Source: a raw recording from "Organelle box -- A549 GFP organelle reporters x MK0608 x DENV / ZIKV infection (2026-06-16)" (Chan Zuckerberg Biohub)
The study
Live human lung adenocarcinoma A549 cells carrying a GFP organelle marker and an mCherry virus reporter are filmed with or without dengue or Zika virus, and with the replication inhibitor MK-0608 or its solvent DMSO.

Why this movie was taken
It is one of 16 fields of the Zika plus DMSO (no drug) arm with this marker; the collection allows comparison with drug-treated and uninfected wells. Top left: TOMM20-GFP (mitochondrial outer membrane), maximum projection that may not span the whole cell depth. Top right: label-free phase, one plane. Bottom left: mCherry pAL17, a Zika translocation sensor; from general knowledge, not the record, such sensors are anchored in the endoplasmic reticulum and are designed to enter the nucleus once cut by viral protease. Bottom right: merge, GFP green, mCherry magenta. Spinning-disk confocal, 0.353 µm per pixel; four frames at 0, 6, 12 and 18 h after the first, which was taken a few hours after virus was added (exact delay and dose not given). Cells can move, divide or detach unseen between frames. Gamma 0.7, fixed contrast, bright parts can saturate; no bleaching, drift or focus correction.

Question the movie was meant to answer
Do the sensor's location, the mitochondria and the cells' appearance change over 18 h in virus-exposed, undrugged cells, and in which cells?

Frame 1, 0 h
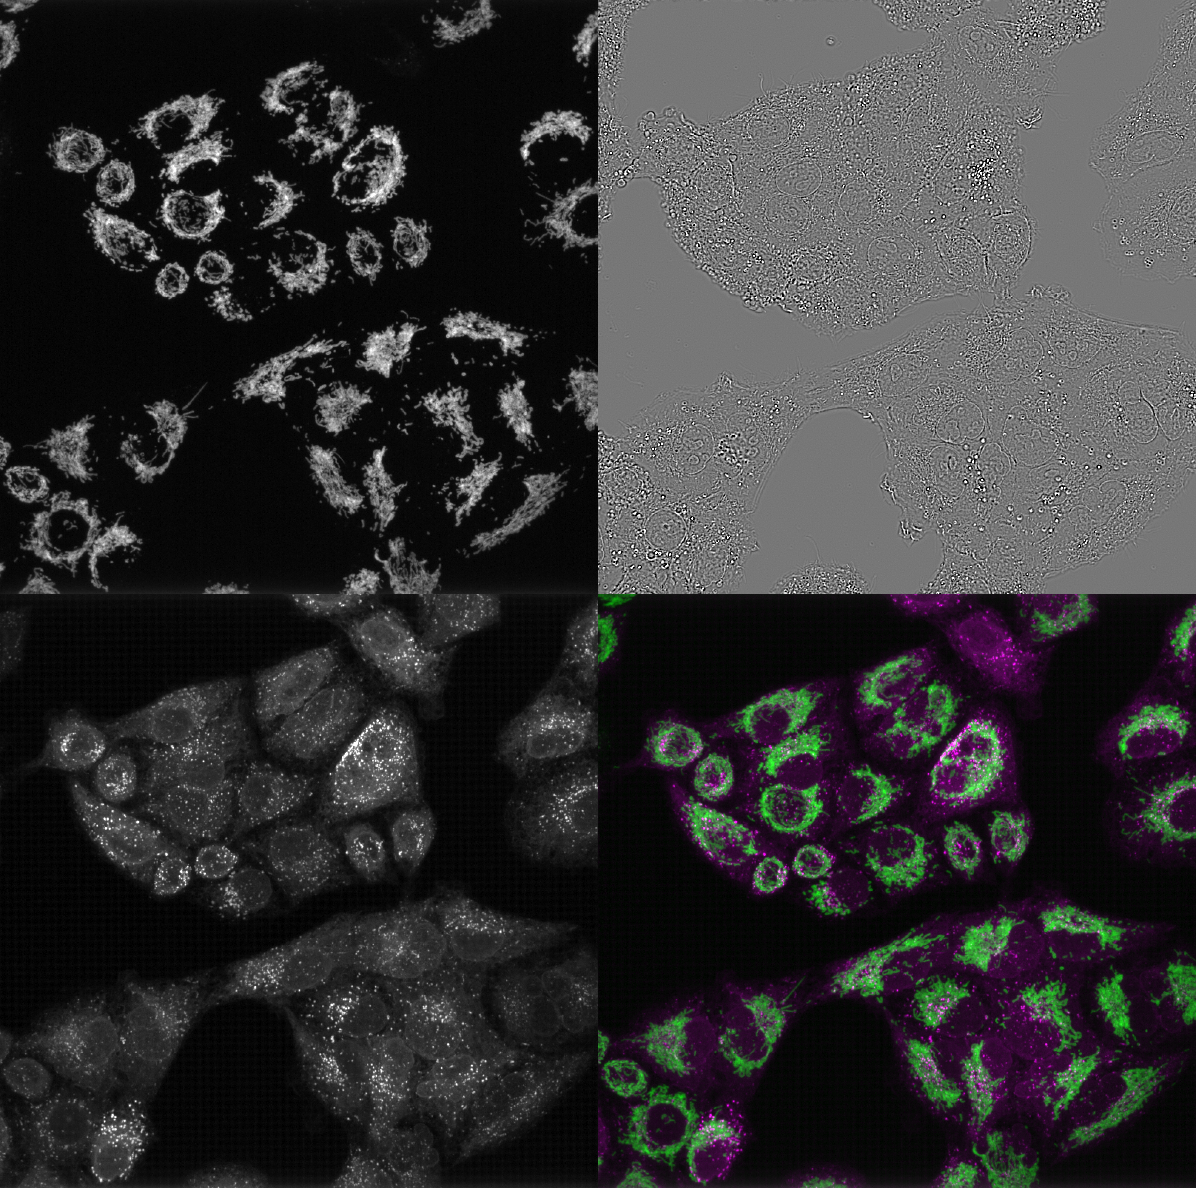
These A549 lung epithelial cells carry two readouts of a Zika infection. In general, Zika RNA is translated at the endoplasmic reticulum into one polyprotein, which the viral NS2B-NS3 protease and host enzymes cut up; replication then proceeds on remodelled ER membrane. If pAL17 works as such sensors are designed to, the protease should also release its mCherry from the ER, so nuclear mCherry would report protease activity in that cell. TOMM20-GFP shows whether mitochondria, which contact the ER and host antiviral signalling, change their network or position. With no drug present, replication is free to proceed.

A few hours after virus was added, the cells look largely intact: they lie flat in cohesive islands, with granules in phase but no widespread rounding or detachment. Mitochondria form dense filamentous networks, capping one side of the nucleus in many cells and ringing it in others, including several small cells at the upper island's edge. The sensor is mostly diffuse and punctate outside the nucleus, and no nucleus stands out as clearly filled, though overlying cytoplasm could mask weak entry. The puncta are possibly lysosomes holding acid-resistant mCherry. Sensor level varies widely between cells, and one cell at the top has sensor but almost no TOMM20-GFP, so each cell needs its own baseline. Infection cannot yet be assigned to any cell.

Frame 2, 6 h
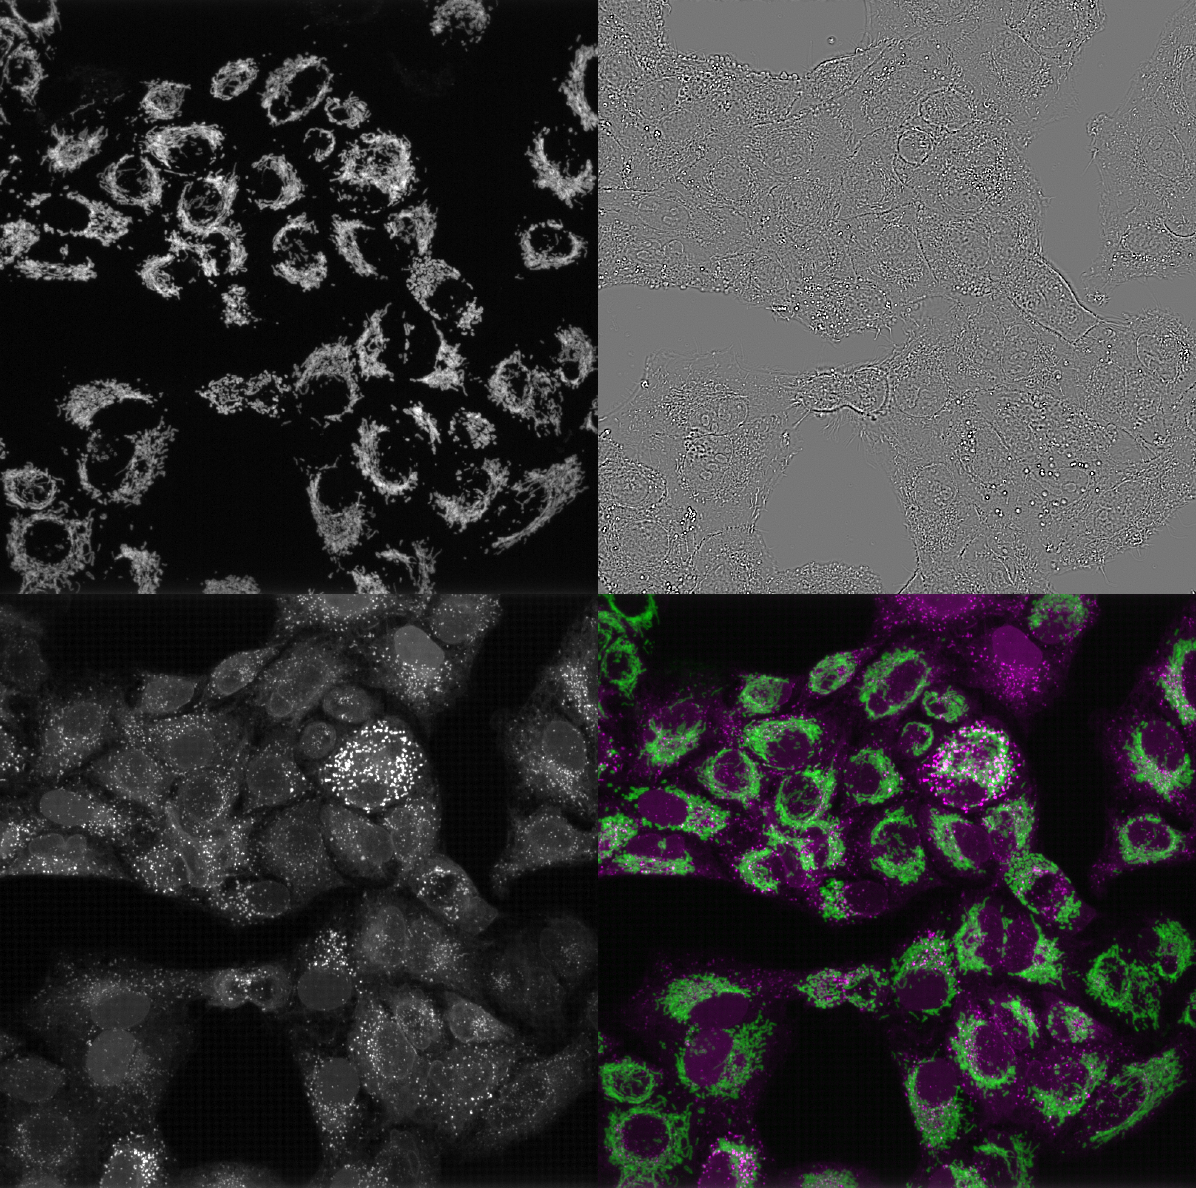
Some cells now probably contain active viral protease: pAL17 fills their nuclei evenly and above the surrounding cytoplasm, as expected if cleavage frees mCherry from the ER to be imported. The clearest are the top cell with almost no TOMM20-GFP, two neighbours in the lower-left island, two cells along the left side of the lower-right island and one at the left of the upper island. Many neighbours lack this filling, so infection appears asynchronous or incomplete. An uninfected, drug-treated field at the same time shows no comparable filling, which makes host cleavage or leak a poor explanation.

Mitochondria do not yet respond with the sensor: filled cells with TOMM20-GFP mostly keep filamentous networks beside the nucleus. The conspicuous short, fragmented mitochondria belong to two other cells that are probably dividing. One, between the lower islands, is pinched into two halves; the other, at the junction of the upper and lower-right islands, has a sensor-excluding central area, as condensed chromosomes would leave, with mitochondria pushed aside. Mitotic kinases normally drive mitochondrial fission so that daughters inherit a share [PMC8595210], so this needs no virus. The brightest cell has gained coarse puncta, probably lysosomal or aggregated sensor, not translocation. Cells remain spread and have migrated enough to join the islands, so there is no widespread cytopathic effect.

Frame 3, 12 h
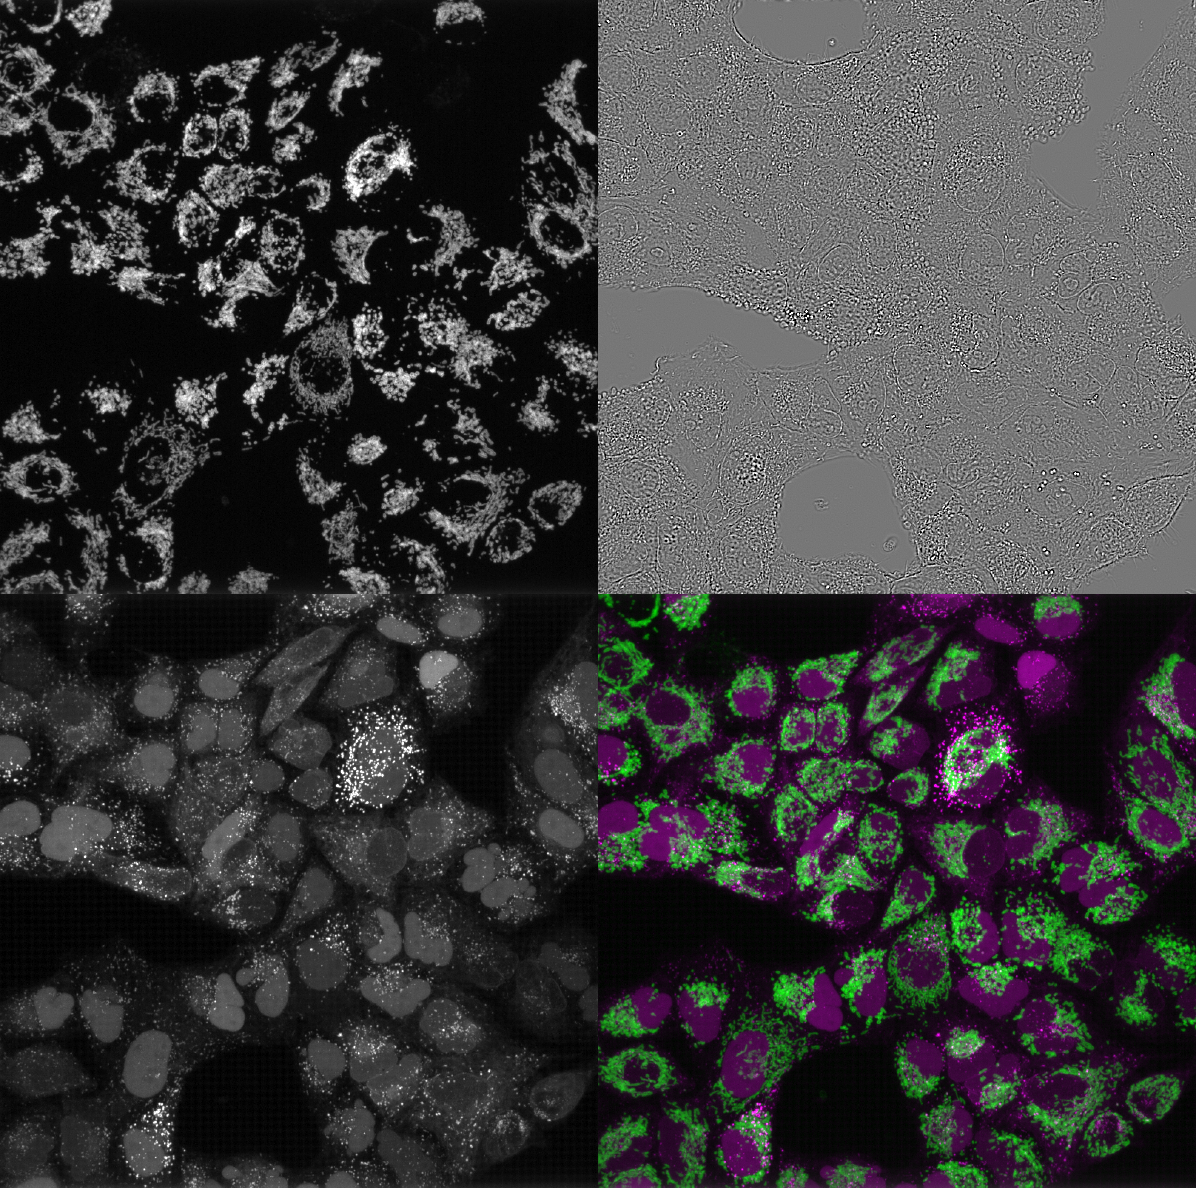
Viral protease activity has probably spread to most of the culture: evenly pAL17-filled nuclei, a minority at 6 h, now make up roughly three quarters and appear across all the islands. Asynchronous first infections catching up would explain this, with some secondary spread possible. The remaining quarter, including two elongated cells in the upper island, still keep the sensor largely outside the nucleus. Uninfected cells at this time do the same, so the relocation depends on virus.

Mitochondria have changed too. Many networks have broken into short rods and dots clumped beside the nucleus, suggesting more fission or less fusion, and more so on average around filled nuclei than unfilled ones. The link is loose: one filled cell in the lower-left island keeps long filaments. Many filled nuclei are indented, with mitochondria packed in the concavity. In other work on A549 cells, Zika replication vesicles gather on one side of the nucleus, and in West Nile infection mitochondria condense onto them [PMC13288479]; that probably applies here, though ER and viral proteins are unlabelled. Lobing alone is not a viral sign, because some nuclei were already lobed at 0 h and uninfected cells have them too; filling also makes outlines easier to see.

Phase shows more granules, but cells remain attached and spread, closing gaps between islands, so organelle remodelling precedes any widespread death.

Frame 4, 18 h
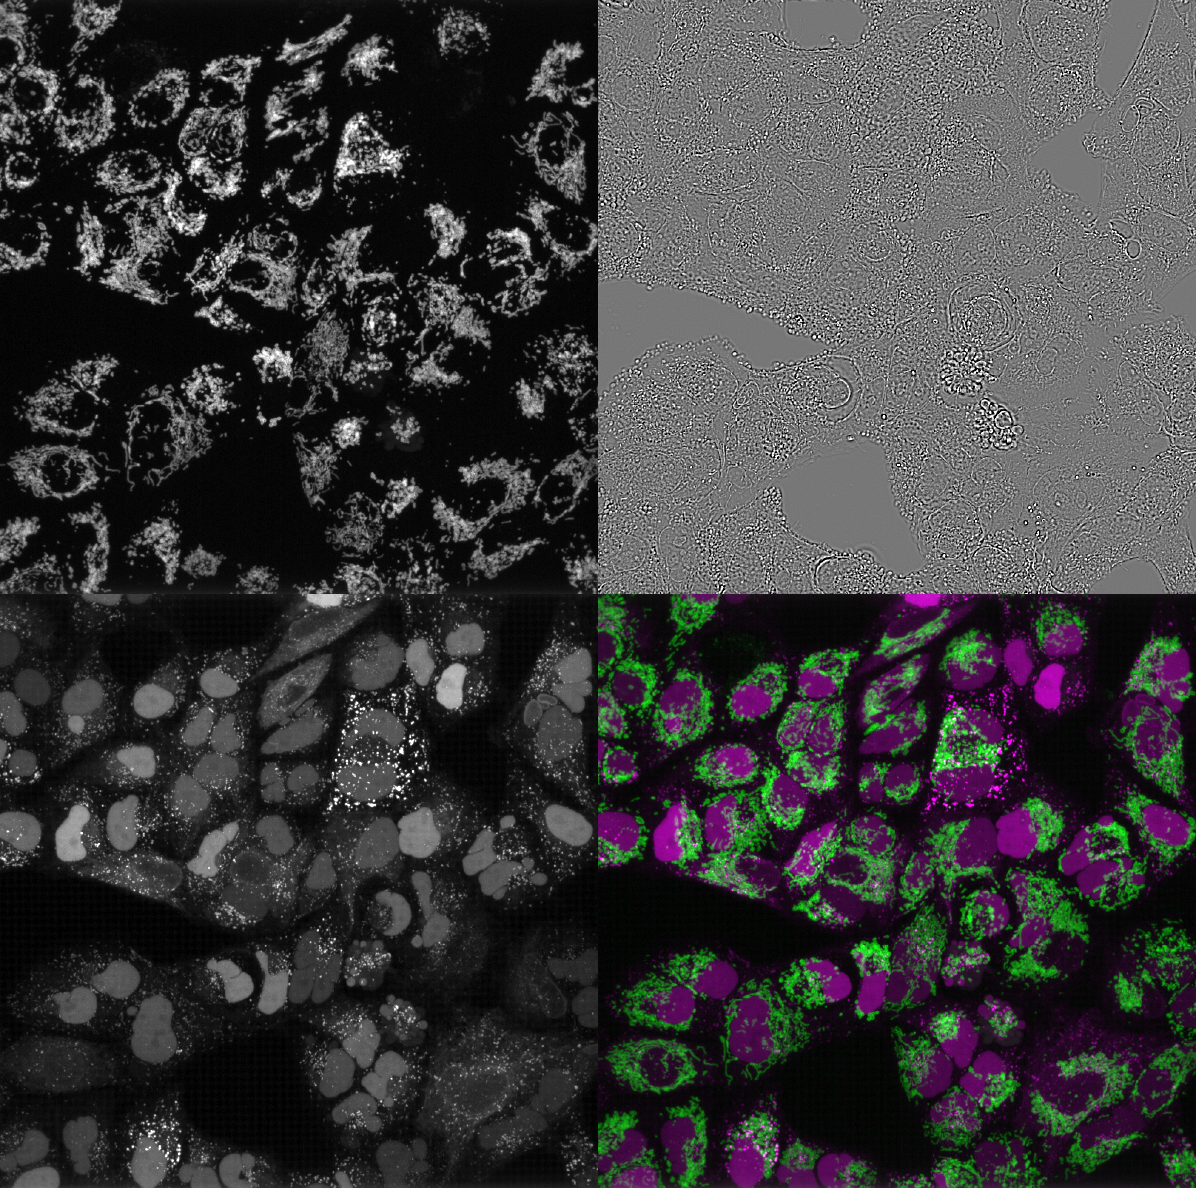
Protease activity has probably continued to accumulate. pAL17 now fills about nine in ten nuclei and stands out more sharply against dimmer cytoplasm, including in the TOMM20-poor top cell, as expected if cleaved sensor keeps being imported. The two elongated upper cells and a few others still hold much of it outside the nucleus, so response remains uneven. Uninfected cells still show no such filling.

The first clear deaths appear. Two neighbouring cells where the islands meet have rounded and blebbed, with clumped mitochondria and sensor in rounded fragments. This looks like apoptosis, probably infection-driven, though sporadic death is possible. Close by, two large, smooth-edged round bodies in phase are whole cells: each holds its own filled nucleus and mitochondria, is partly ringed by a sensor-poor halo, and lies against a neighbour whose nucleus is bent aside. In one, the crescent nucleus curves around that cell's own mitochondria, much as a cell at this spot did at 12 h. This resembles cell-in-cell invasion (entosis), where the outer nucleus becomes a crescent around a vacuole [PMC10907354], but tight packing without engulfment is possible.

Mitochondria across the field remain about as short as at 12 h, whereas those in uninfected fields changed little. Individual cells still differ: several filled cells, including the lower-left one, have long filaments. Fragmentation therefore accompanies infection in the population but does not mark each filled cell. Phase granules have increased again, and most cells remain attached and spread.

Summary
Zika polyprotein is made at the endoplasmic reticulum and cut partly by the viral NS2B-NS3 protease. If pAL17 works as designed, that protease also frees its mCherry to enter the nucleus, so nuclear filling reports infection cell by cell. At 0 h the A549 cells were spread in islands, with filamentous mitochondria and the sensor mainly outside nuclei. By 6 h a minority had evenly filled nuclei, by 12 h roughly three quarters across every island, and by 18 h about nine in ten, now against dimmer cytoplasm. This fits asynchronous first infections, perhaps some spread, and continued cleavage and import.

Mitochondria fragmented at 6 h mainly in two probably dividing cells. By 12 h they were shorter and clumped beside many nuclei, and on average stayed so at 18 h, yet several filled cells kept long filaments, so fragmentation is a population trend and not a marker of each infected cell. Many filled nuclei were indented around the mitochondria. Cells migrated, islands merged and the field became more crowded and granular. Most cells stayed attached, and two rounded, blebbing cells, probably apoptotic, appeared only at 18 h.

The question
Sensor relocation is clear: few cells at 6 h, most at 12 and 18 h, with exceptions including two elongated cells in the upper island and a large flat cell in the lower-right island. Comparison fields support a viral cause: two uninfected fields never showed it through 18 h, a second field of this well did, and in two Zika fields with MK-0608 it came later, in few cells at 12 h and many at 18 h. The drug blocks the viral polymerase, which in Vero cells begins detectable RNA production at 10 to 12 h [PMC4862633], so it appears here to delay the signal without abolishing it; incoming RNA can still be translated. Mitochondrial shortening and granularity also rose most in the undrugged Zika fields, but modestly. Each condition is one well, so well effects remain possible, and the deaths cannot be assigned to virus. Viral protein staining is needed to confirm which cells are infected, and six-hour gaps prevent reliable tracking of most cells.

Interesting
1. Two round bodies in phase at 18 h contain filled nuclei and mitochondria, and each lies against a neighbour with a bent nucleus across a sensor-poor halo. That favours cell-in-cell structures over empty vacuoles. Crowding may suffice to cause them. Confidence is moderate for whole cells, low for engulfment; membrane-labelled z-stacks at short intervals, with and without virus, would test it.

2. Lobed or clustered filled nuclei appear at 12 and 18 h, notably in the lower-right island. Lobed nuclei were already present there at 0 h and occur in uninfected cells, so lobing is partly a trait of this line that filling makes visible. One-sided indentation with mitochondria in the hollow is the better candidate for a viral effect, since Zika vesicles cluster on one side of the nucleus in A549 cells [PMC13288479]. NS3, ER and lamin labels would separate these.

3. The brightest cell accumulates coarse sensor puncta from 6 h and fills its nuclei late: nuclear signal is not clearly raised at 6 h but is about twice that of the surrounding cytoplasm at 18 h, when two filled nuclear profiles lie within its puncta. Lysosomal capture or aggregation may delay cleavage or import, or it may simply overexpress sensor or have been infected late. Confidence is low; LAMP1 staining and NS3 staining across expression levels would help.

